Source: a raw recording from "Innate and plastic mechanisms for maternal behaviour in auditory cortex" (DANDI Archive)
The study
Mouse pups away from the nest emit ultrasonic distress calls, and virgin females can learn to retrieve them while co-housed with a mother and litter. The authors imaged calcium in excitatory or inhibitory auditory cortex neurons of female mice during tones, recorded pup calls and tempo-morphed calls, asking how much of the sensitivity to calls is innate and how experience and oxytocin shape it.

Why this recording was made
It is one of many, collected to compare responses to calls across animals and call types; it was not chosen for what it shows and may be uneventful. It is in vivo two-photon imaging of excitatory neurons in the left auditory cortex of a pup-experienced (co-housed) C57BL/6 virgin female. The calcium indicator is not named; a cell brightens as calcium rises with firing. Prototypical calls (most common interval between syllables) and non-prototypical calls were played; the session label suggests j1a, j8a and j3a, but sound times are not stored. One grey panel, 3.9 frames per second, 0 to 59.14 s, raw frames 52-285 of 926. Three-frame running mean (0.8 s), slight smoothing, fixed contrast, gamma 0.7. No correction for motion or bleaching, so shifts of tissue or focus can mimic brightness changes. Scale not recorded; the picture may be rotated or mirrored.

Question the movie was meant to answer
Do excitatory neurons change in brightness while pup calls are played, and if so which cells, when and for how long?

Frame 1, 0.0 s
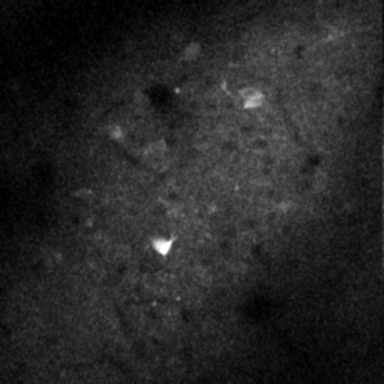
This is a patch of living auditory cortex in which excitatory neurons, mostly pyramidal cells in such tissue, carry a calcium indicator. When sound-driven input from the thalamus and neighbouring cortical cells makes a neuron spike, voltage-gated channels admit calcium and the indicator brightens within a fraction of a second, then fades over about a second or more as pumps clear the calcium. Local inhibition usually keeps such firing sparse. In this co-housed virgin, the recording asks which cells respond to pup calls, and whether calls with the usual syllable timing drive them differently from retimed ones.

At the start, most of the network looks quiet: few somata stand out from the diffuse glow of neuropil, the mesh of fine dendrites and axons. One angular soma with a short process, probably a dendrite, is by far the brightest. A second soma has a bright rim around a dimmer centre, as expected if the indicator is kept out of the nucleus, and several others are faint. Dark patches and thin dark tracks are probably blood vessels, which lack indicator. A single frame cannot separate recent firing from heavy indicator expression or chronically high calcium, so the bright cell is not yet evidence of a call response.

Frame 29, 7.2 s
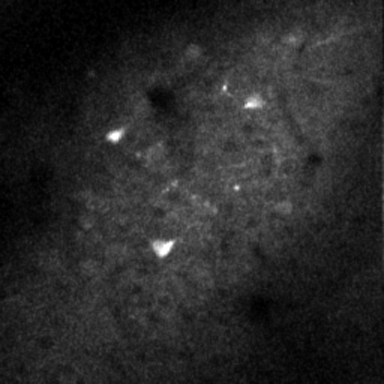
Individual neurons fire at different times here rather than as one population. The angular soma dims to about half over the first two seconds, stays low to about 6.5 s, then is bright again by 7.2 s. That fall and return suggests calcium being cleared after one burst of spikes and admitted by another, so its initial brightness was not just heavy expression. The soma beside the dark vessel patch rises from about 2 s, sags by roughly two fifths by 5 s and recovers by 7 s, which probably means two overlapping bursts rather than one steady discharge. Against the edge of the rimmed soma, a triangular soma with a short process flares near 3.6 s and more weakly near 7.1 s while the ring hardly changes, so two touching neurons probably lie here.

A thin process and its bright end also light up at 2.3-3.6 s. The process fades by 4.9 s while the end lingers, dimmer, to 7.2 s, perhaps a dendrite crossing the plane whose thin part clears calcium faster.

Vessels stay within about a quarter of a soma's width while cells change in opposite directions, so tissue shift alone is unlikely, though small focus changes could add to it. Without sound times, spontaneous firing and call responses remain indistinguishable.

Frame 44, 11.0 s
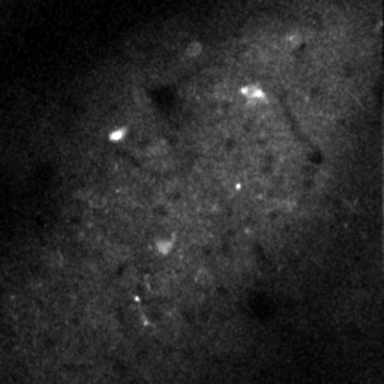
The angular neuron is probably ending a burst of firing while others remain active. It stays bright until about 8.4 s, then dims steadily to 11.0 s, as expected when spiking slows and pumps clear calcium faster than it enters. The neuron beside the vessel patch remains bright throughout, so the network is still not acting together.

The two touching neurons now trade places. The triangular one fades by about 8.4 s and stays low, then the rimmed one brightens several-fold between 10.2 and 11.0 s. Tissue barely moves during this rise, and the light fills the ringed soma rather than its neighbour, so fresh spiking in that one cell is the likeliest cause.

The process and bead that lit near 3 s light again at 7.7-8.4 s, and once more the thin part fades first while the bead stays bright. That repeat fits calcium clearing faster from a thin branch. Other fine processes come and go within a frame or two, and a pair of beads on a fine process persists from 7.7 s. Some vessel tracks sharpen as well, so small focus shifts may expose part of this. A link to calls remains untestable.

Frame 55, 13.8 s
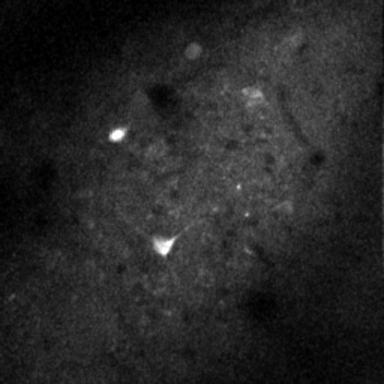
The angular neuron has probably begun a new burst of spikes just as the rimmed neuron falls quiet. Its soma stays dim until about 12.8 s, rises slightly by 13.3 s and is bright at 13.8 s. Two processes, probably dendrites, now extend from its corners, one long and clear, the other faint. In other pyramidal cells, spikes travel back into dendrites and open calcium channels there, though not in every branch [PMC8979587], which would light soma and branches together. Tissue moves by only a small fraction of a soma's width during this rise, so calcium entry is more likely than a change of slice.

The rimmed neuron peaks near 11.5 s, then fades with a time constant of about 1.4 s, as expected when firing slows and calcium is cleared. The round soma near the top brightens weakly from about 10.5 to 12.8 s and eases again. The neuron beside the vessel patch stays bright, so activity remains uncoordinated.

This is the angular neuron's second visible rise, about 7 s after the first. A repeated sound could produce that spacing, but two rises without sound times cannot show it.

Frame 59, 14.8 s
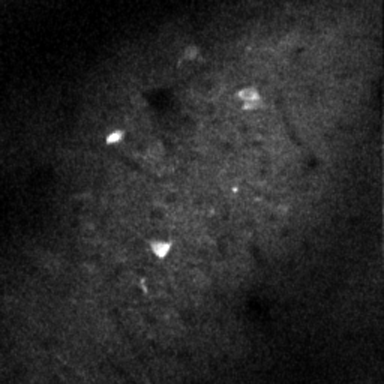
The tissue itself moved here, perhaps because the brain shifted as the mouse breathed, licked or moved. Between about 14.1 and 14.8 s, vessels and cells slide together in one direction, and the optical slice probably changes too. The angular neuron loses its two dendrites from view while its soma stays bright. That suggests the slice has left the branches, although thin branches can also clear calcium before a soma does. A short process appears beside it, and one of two midfield beads disappears.

Both touching neurons brighten from 14.3-14.6 s: the rimmed one regains a clear ring, and the triangular one shows as a second bright piece against it. Fresh spiking in both is possible, but because the rise begins with the displacement, a new slice through the pair could explain part of it. This differs from the rimmed neuron's rise near 11 s, which came while the tissue was almost still.

The angular neuron and the one beside the vessel patch stay bright across the shift, so their high calcium is the firmer finding, though not a call response.

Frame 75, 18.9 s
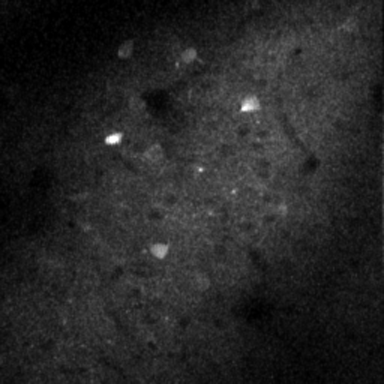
Several neurons brighten in a staggered sequence here, the closest the network has yet come to shared activity. The triangular neuron of the touching pair climbs to a peak near 15.8 s, with a long process on one side and a shorter one on the other, probably dendrites, while the rimmed one peaks near 15.3 s and then fades under it. The round soma near the top follows, peaking near 16.2 s with short processes at its base. A previously dark soma beside it appears last, peaks near 17.1 s and is down by about half at 18.9 s.

The tissue has nearly stopped sliding by 15.4 s, and the triangular neuron then dims smoothly, so calcium entry and clearance fit these later changes better than movement. Shared input could recruit cells over one or two seconds, but the sequence follows the preceding displacement, so body movement, arousal or a slow depth change are alternatives to sound. Fine distant processes also surface at 15.6-16.9 s.

The angular neuron instead fades over about four seconds, with a small pause near 18.2 s, suggesting its second burst is ending. The neuron beside the vessel patch stays bright.

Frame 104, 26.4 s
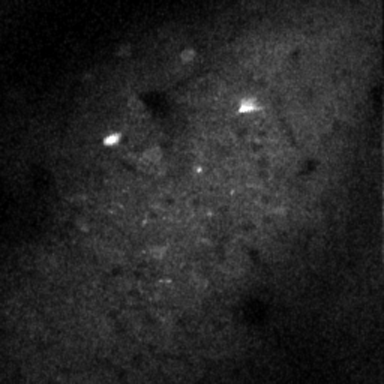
The triangular neuron and the one beside the vessel patch probably begin firing again together, the first shared rise in this pair. Both dim from 18.9 to 25.1 s, as expected when calcium clearance outpaces entry, then roughly double by 26.4 s, starting within the same half second. The tissue hardly moves sideways at the onset, so calcium entry is likelier than displacement, though a small depth change is not excluded. Shared input, perhaps sound-driven, could do this; so could coincidence.

The angular neuron does not join. It fades almost to background by 25.1 s, probably clearing calcium without new spikes. With no rise near 20 s, its 7 s spacing was not a reliable rhythm, though a cell may skip a repeated sound. The soma beside the round one also keeps fading.

Between 21 and 23 s, with the tissue almost still, activity appears away from the large somata. The neuropil brightens by about a tenth near 21.4 s as a distant ringed soma flashes for under a second; a process near the vessel patch lights at 21.5 s, a bead cluster peaks at 22.5 s and a branched process crosses beside the dim angular soma. A pair of beads lasts from 20.2 to 25.1 s. These are probably axons or dendrites of other cells, perhaps briefly sharing input.

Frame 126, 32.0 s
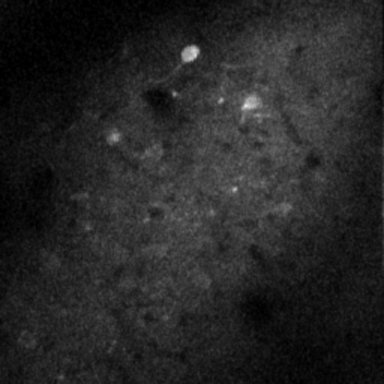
The round neuron near the top probably fires its strongest burst so far. Its soma stays faint until 30.2 s, brightens by 31.0 s and is about five times brighter by 32.0 s, when a thin process, probably a dendrite, runs from it toward the vessel patch. Because the soma was already in the slice and brightens before the main displacement near 31.7 s, calcium entry through spike-opened channels explains it better than movement alone.

The pair that rose together now separates. The neuron beside the vessel patch fades steadily from about 27 s with a time constant near 3 s, as expected when clearance outpaces entry, while the triangular neuron stays bright to 31.5 s. Their shared rise therefore did not mean lasting coordination. The angular neuron stays close to background.

The midfield bead and its process light again at 29.0-30.0 s with little sideways movement, probably another calcium signal in the same fine branch.

A brief displacement near 27 s rounds the triangular soma without dimming it. By 32.0 s vessels and somata have shifted again and a ringed soma surfaces far away, so the triangular neuron's abrupt dimming then is probably partly a change of slice. Whether a call triggered the round neuron cannot be told.

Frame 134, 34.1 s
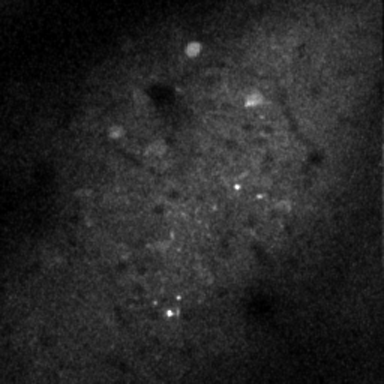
The round neuron is probably clearing calcium after its burst. Its soma dims gradually from 32.0 to 34.1 s, without a second rise. Its dendrite fades sooner and is nearly gone by 33.0 s; a thin branch could clear calcium faster, but the tissue also moves repeatedly here, so a changing slice probably contributes.

The triangular neuron keeps some raised calcium. It loses its extra processes by 32.8 s, yet one corner brightens to a peak near 33.0-33.3 s before the cell eases to about half its 31 s level. Continued weak spiking is possible, though that corner may be the base of a dendrite entering the slice. The angular neuron remains near background; fine processes beside it light at 32.5-33.5 s, probably belonging to other cells since its soma does not follow.

Away from these somata, compact bright points appear: one far from them from 32.8 s, joined by neighbours by 34.1 s, and two midfield beads that peak at different times. They may be active dendrites or axons crossing the plane. However, the distant ringed soma vanishes and the vessels shift over the same interval, so movement could reveal them too. No shared call response is evident.

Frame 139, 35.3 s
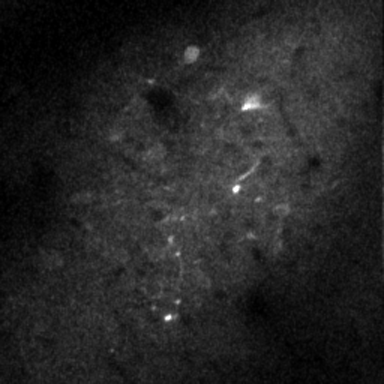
A fine branch in midfield probably admits calcium again. Its bead has already brightened, and a thin process appears from it at 34.3 s, is longer by 34.6 s and persists to 35.3 s. The same bead and process lit near 3, 8 and 29.5 s, so this is a recurring signal in one structure rather than a chance exposure each time. The tissue is almost still at 34.3-34.6 s, which supports calcium entry, but it slid just before, so a small depth change is not excluded. The angular soma stays dark meanwhile, so spikes travelling back from that cell do not explain it. The bead may be where a dendrite turns through the plane.

Between about 34.6 and 35.1 s vessels and cells slide together. Bright points briefly look double, probably because averaging mixed two positions. With this shift, a fine beaded process surfaces beyond the angular neuron and the neuron beside the vessel patch, already dim, fades further, so these are poor evidence of firing.

The triangular neuron's corner and a short process brighten by 35.1 s; fresh spiking or a new slice could explain this. The round neuron keeps dimming slightly, so no shared response is visible.

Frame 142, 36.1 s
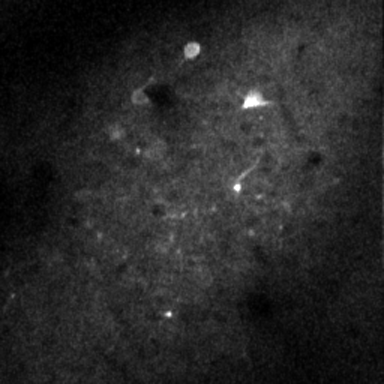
Several neurons brighten within about half a second, and shared input is a real possibility although tissue movement blurs it. At the vessel patch's edge, a ringed soma with a process along the vessel emerges between 35.6 and 36.1 s. A faint outline was there before, and it lies apart from the neuron beside the patch that dominated earlier, so this is another cell becoming roughly three times brighter. Its dark centre fits a nucleus without indicator.

Over the same time the round neuron nearly doubles and shows a faint process toward the vessel patch, and the triangular neuron fills in and its side process brightens steadily. The angular neuron stays near background, so the rise is selective.

Vessels and cells drift together by roughly a fifth of a soma's width, the dim neuron beside the patch partly recovers and the beaded process beyond the angular neuron disappears, so a changing slice probably contributes. Background texture stays about as similar as over other short intervals, however, which argues against a large depth jump. The midfield bead stays bright. Without sound times, a joint call response remains unproven.

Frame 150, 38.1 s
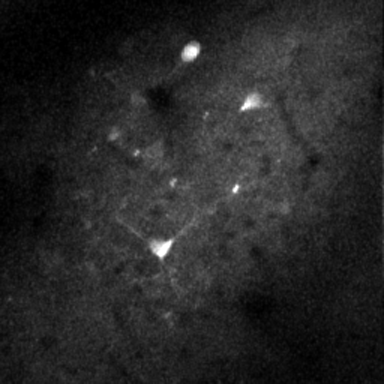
The angular neuron probably fires a strong new burst after more than ten seconds near background. Its soma is barely visible at 36.9-37.1 s, clear by 37.6 s and about ten times brighter over background by 38.1 s, with a dendrite lighting on each side. The tissue is almost still until 37.9 s and its background texture does not change unusually, so spike-driven calcium entry in soma and dendrites explains this better than a new slice. The same two dendrites lit with its burst at 13.8 s.

One dendrite points toward the midfield bead, but that bead and its process were bright for seconds while this soma was dark, so they are probably not simply following this cell's spikes. The process beyond the bead fades as the soma rises.

The round neuron climbs to its brightest level yet, passing its 32.0 s peak by 37.1 s, probably with further spiking. The ringed soma at the vessel patch fades, as does the triangular neuron, which loses its side process. Two strong rises and two declines within a second or two show partial overlap, not a common response.

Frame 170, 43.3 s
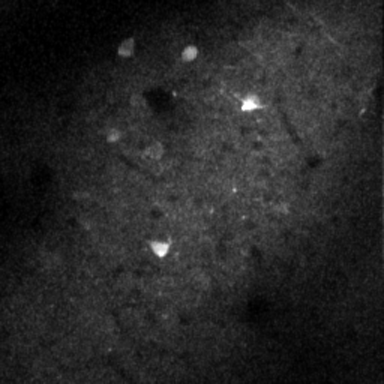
The triangular neuron probably starts a new burst after several seconds of falling calcium. Its soma dims to about 40.7 s, changes little at 41.5 s, then brightens through 42.5 s to a peak at 43.3 s, when a process shows at one corner. The tissue slides by about a fifth of a soma's width during this rise, and nearby beads and fine processes change from frame to frame, so a change of slice may contribute to what is probably calcium entry. Its rimmed partner brightens only briefly near 39.7 s.

The angular neuron loses its dendrites by 39.7 s while its soma stays bright to about 41 s and only then eases. Either the slice left the branches or they cleared calcium first. The round neuron fades smoothly from 38.5 s with a time constant near 5 s, undisturbed by small tissue shifts, which is strong evidence that its signal is calcium being cleared. The midfield bead fades similarly.

A soma beside the round neuron emerges at 42.5-43.3 s, probably the one that faded before 25 s. It rises with the triangular neuron, but distant processes surface too, so shared input, including a call response, remains unproven.

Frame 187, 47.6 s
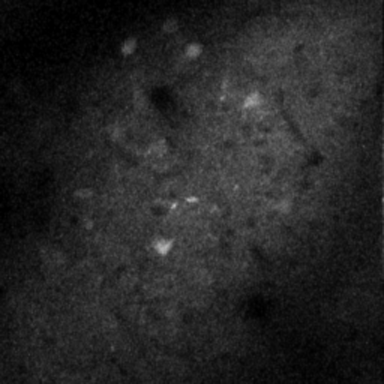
The triangular neuron is probably clearing calcium after its burst, until a change of slice takes over. Its soma dims gradually from about 44.0 to 46.1 s with almost no sideways shift of the vessels, and its corner process is lost by 44.8 s. A thin branch could clear calcium faster than the soma, though a small depth change could also hide it. The angular neuron instead holds its brightness and rises slightly to 46.1 s, so the two cells are not acting together. The soma beside the round neuron peaks near 44 s and then declines.

Between 46.1 and 47.6 s the tissue moves through the slice. The triangular soma turns round and then faint, the angular soma blurs and dims to about half, and the round neuron and its neighbour continue to fade. This joint loss therefore does not show that they stopped firing together. A faint soma emerges between the round neuron and its neighbour by 46.1 s, slightly before the main shift.

Two short processes, probably pieces of one dendrite or axon, appear near the angular neuron at 46.9 s and persist. They may carry calcium signals, but movement could simply have exposed them. No call response can be identified.

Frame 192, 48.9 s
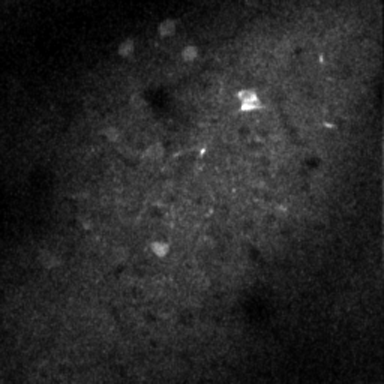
The two touching neurons now brighten together, probably through renewed firing as well as a return to focus. The rimmed soma is faint at 47.9 s and by 48.4 s shows a bright rim around a dim centre, as expected for a cut through an indicator-free nucleus. The triangular soma against its edge follows within a fraction of a second and keeps brightening to 48.9 s, with a short process, probably a dendrite base, at one corner. Both exceed their levels of 46.1 s, before the displacement: the triangular one by about 1.6 times and the rimmed one by about four times. Simple refocusing of fading cells would not do that, though the tissue is still settling, so the size of the rise is uncertain.

The angular neuron stays low although the tissue is nearly back in place, so its fall was probably mostly calcium clearance. The new soma between the round neuron and its neighbour gains a clear outline, and the two short processes near the angular neuron disappear. A midfield bead appears at 48.1 s and then gains a thin process, while two distant process fragments surface. These may be active dendrites or axons, or exposed by the shift. Joint firing of the touching pair could reflect shared input; a call response cannot be shown.

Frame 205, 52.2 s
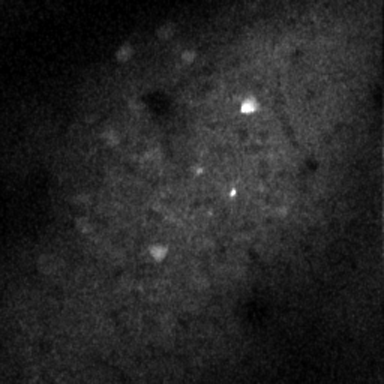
The angular neuron probably fires briefly. Its soma nearly doubles by about 50 s, when a short process, probably a dendrite, stands at one corner, then both fade by 52.2 s. The tissue is almost still sideways from 49 to 51.5 s, which favours calcium entry, but beads and fine processes surface around it, two distant process fragments vanish and a vessel track sharpens, so a depth change may contribute.

In midfield, one bead and its process fade while the recurring bead brightens several-fold from about 49.2 s and regains its process by 49.9 s. The process is lost by 52.2 s while the bead stays bright, the same order as in its earlier events. A thin branch may clear calcium faster than the bead, or the bead may be where a dendrite turns steeply through the plane.

The touching pair separates again: the triangular neuron holds a high plateau, which fits continued spiking, while the rimmed one loses about half its signal and its ring is no longer seen. The round neuron and the two somata near it dim, and the tissue shifts slightly at the end. The angular neuron and the recurring bead rise at about the same time, but with so many cells falling, no common call response is evident.

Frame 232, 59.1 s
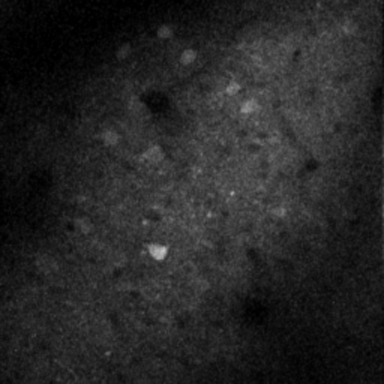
Three neurons fire in turn while the triangular one clears its calcium. The round neuron rises about threefold between 52.5 and 53.5 s, the soma between it and its neighbour rises sharply from 53.8 to 55 s, and the angular neuron more than triples from 55.8 to a peak near 56.6 s, then eases. The angular rise comes while the tissue is almost still, so spike-driven calcium entry is its likeliest cause. The triangular soma dims from 52.2 to 56.3 s and again to 59.1 s; a short-lived rebound near 57.3 s coincides with a displacement that rounds its outline, so that is probably movement. The midfield bead falls to a faint spot.

A branched process, probably a dendrite or axon, appears beside the angular soma by 54.0-54.5 s and is mostly lost by 56.8 s. It lights up while that soma is dim and occupies the place of the one seen near 22.5 s, so it probably belongs to another cell. A distant process appears with it, so a small depth change may contribute. A faint soma emerging beside the triangular neuron by 59.1 s is uncertain.

Over the movie, individual neurons vary for seconds at a time with little coordination; without sound times, none can be called call-responsive.

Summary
Sound-driven and local inputs make auditory cortex pyramidal cells spike; calcium enters, the indicator brightens, and pumps restore it over seconds. Here individual neurons do this in turn, with decay time constants of roughly 1.4 to 5 s.

The angular neuron, which stands alone, is bright at 0 s, rises near 7 and 13.5 s, sinks almost to background from about 23 to 37 s, then fires strongly at 37-38 s with dendrites lit, and more weakly near 50 and 56 s. Two touching neurons behave differently from each other: the rimmed one flares alone at 11-12 s and with its partner near 15 and 48.5 s, while the triangular one peaks near 3.6, 16, 27-29, 36, 43 and 49-52 s. The neuron beside the vessel patch is raised from about 2 to 31 s, with dips near 5 and 25 s, then low. The round neuron rises weakly near 16 s, clearly at 31-32 s, most at 36-38 s and again near 53 s. Tissue movements, mainly near 14.5, 27, 32-35, 38, 47 and 57 s, also change which structures are visible.

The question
Partly. Excitatory neurons do change brightness, mostly for seconds and at different times. The best evidence is rises while the tissue is almost still: the rimmed neuron at 10-11.5 s, the angular neuron at 13-14, 37-38 and 56 s, and the triangular and vessel-patch neurons together at 25-26 s. The round neuron's smooth decay from 38 to 46 s, despite small shifts, also favours real calcium changes. Depth was not measured directly, but background texture did not separate the bright from the dim states of the main neurons. Some rises cluster, at 14.5-17, 25-26 and 35.5-38 s, but different cells join each time, and two clusters overlap movement. In two other recordings of the same field with other call sets, many of the same somata also vary for seconds at different times. Without sound times, the movie cannot show whether calls caused any of these rises, or whether call timing mattered. I saw no somatic response across the whole population.

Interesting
1. The vessel-patch neuron stays raised for nearly 30 s, but in waves: it drops by about two fifths near 5 s and by more than half by 25 s, and refills each time. Repeated bursts that outpace clearance fit best. I am fairly sure of the signal, less sure of the spike pattern. Simultaneous cell-attached recording would settle it.

2. One midfield bead lights repeatedly, near 3, 8, 29.5, 34-36 and 50 s, with the same thin process in each of these events. It often does so without the angular soma. It could be an axon or dendrite of a cell outside the plane, or a local dendritic event. Its recurrence makes a real calcium signal likely, but its parent cell is unknown. Fast volumetric imaging with a calcium-independent marker would test this.

3. The round neuron often looks filled rather than rimmed. Indicator entering the nucleus accompanies altered calcium dynamics in other cortical neurons expressing GCaMP [PMC9699699], but another recording of this field shows the cell with a dim centre, so a slice grazing its cytoplasm is more likely here. A z-stack with a nuclear marker would decide.

